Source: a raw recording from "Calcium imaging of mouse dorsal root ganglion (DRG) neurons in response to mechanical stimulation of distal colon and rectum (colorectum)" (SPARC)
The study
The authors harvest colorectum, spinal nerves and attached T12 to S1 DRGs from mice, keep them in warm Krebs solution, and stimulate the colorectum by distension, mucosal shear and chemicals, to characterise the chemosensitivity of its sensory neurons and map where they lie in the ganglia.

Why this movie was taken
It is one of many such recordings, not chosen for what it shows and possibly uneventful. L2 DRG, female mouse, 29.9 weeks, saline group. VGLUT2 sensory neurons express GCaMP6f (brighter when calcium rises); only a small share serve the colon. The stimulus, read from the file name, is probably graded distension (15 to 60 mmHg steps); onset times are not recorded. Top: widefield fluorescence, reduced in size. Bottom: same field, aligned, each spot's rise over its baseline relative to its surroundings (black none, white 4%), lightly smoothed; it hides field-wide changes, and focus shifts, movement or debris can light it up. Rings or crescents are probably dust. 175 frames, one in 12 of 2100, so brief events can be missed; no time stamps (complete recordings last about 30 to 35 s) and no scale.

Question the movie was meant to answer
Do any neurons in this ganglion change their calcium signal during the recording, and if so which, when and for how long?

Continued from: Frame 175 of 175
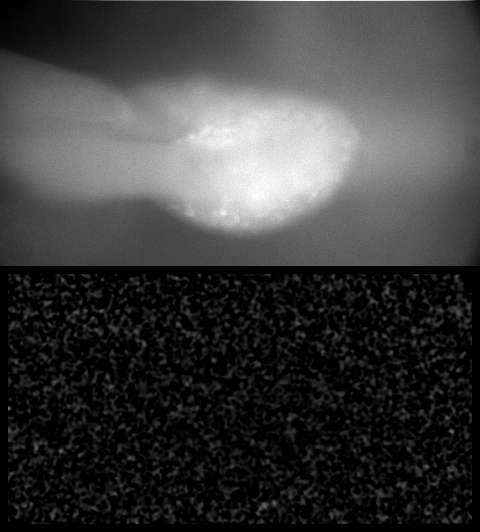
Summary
The L2 ganglion houses sensory somata whose axons run to the periphery and the spinal cord. Colorectal stretch probably opens mechanically gated channels in afferent endings. Spikes that reach the soma admit calcium, which brightens GCaMP6f until the calcium is cleared.

Here the neurons stayed near resting calcium throughout (times assume about 0.19 s per sampled frame). The ganglion itself moved four times, at about frames 25 to 49, 57 to 81, 90 to 113 and 122 to 146. Each displacement lasted about 24 frames, or nearly 5 s, they started about 32 frames apart, and they grew from under a tenth to about a quarter of a soma's width. Two other recordings of this ganglion show the same movements within a frame or two. They probably mark four steps of distension, known in this preparation as 5 s steps of 15, 30, 45 and 60 mmHg [PMC6513768].

One weak, cell-sized spot in the ganglion's body, toward its lower margin, rose at about 3 s (frame 16), faded by about 6 s and never returned. Streaks, arcs and patches elsewhere followed the displacements.

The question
No neuron convincingly changed its calcium signal. The sole candidate lies in the ganglion's body toward its lower margin, in frames 16 to 32, about 3 s. It rose by about 0.6% while the ganglion was still and nearly 2 s before the first displacement, so neither movement nor distension explains its onset well. It remains unresolved between weak spontaneous firing in a deep cell, a local focus change and debris.

The arcs of frames 122 to 147, seen here at frame 136, lie at the same places in recordings at other depths, so they are dust. Compact patches along the lower margin brightened by about 1% in the largest displacement, but they followed the tissue's position even in the pauses. Frames 72, 114 and 166 show no soma above the speckle.

One spike gave more than 3% in a comparable preparation, lasting 1 to 2 s [PMC6513768], and the same kind of change map shows clear round spots in an L6 ganglion of this dataset. Firing in sharp superficial cells is therefore unlikely; deep or weak responses could be missed.

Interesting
1. The ganglion moved in four regular, growing steps. A valve-driven pull through the attached nerves fits best: a recording labelled graded distension in an S1 ganglion shows four holds of the same length and spacing, and an L6 recording with mucosal shear shows none. I am confident the movement is locked to the protocol and fairly confident that it marks pressure. Recording pressure alongside tissue position, with and without a slackened nerve, would test this.

2. No visible L2 neuron followed the presumed steps. Colorectal afferents lie mainly in T13 to L1 and L5 to S1 ganglia [PMC6513768], so L2 may hold few. Retrograde labelling from the colon, with other focal depths imaged in the same ganglion, would show whether any were in view; high-potassium solution would confirm that these cells can respond.

3. The candidate neuron's rise preceded the first step, so it could be spontaneous firing. My confidence is low. Repeated recordings without distension, confocal imaging with a calcium-insensitive reference label, and block of conduction with tetrodotoxin or lidocaine on the nerve would separate firing from debris and focus changes.

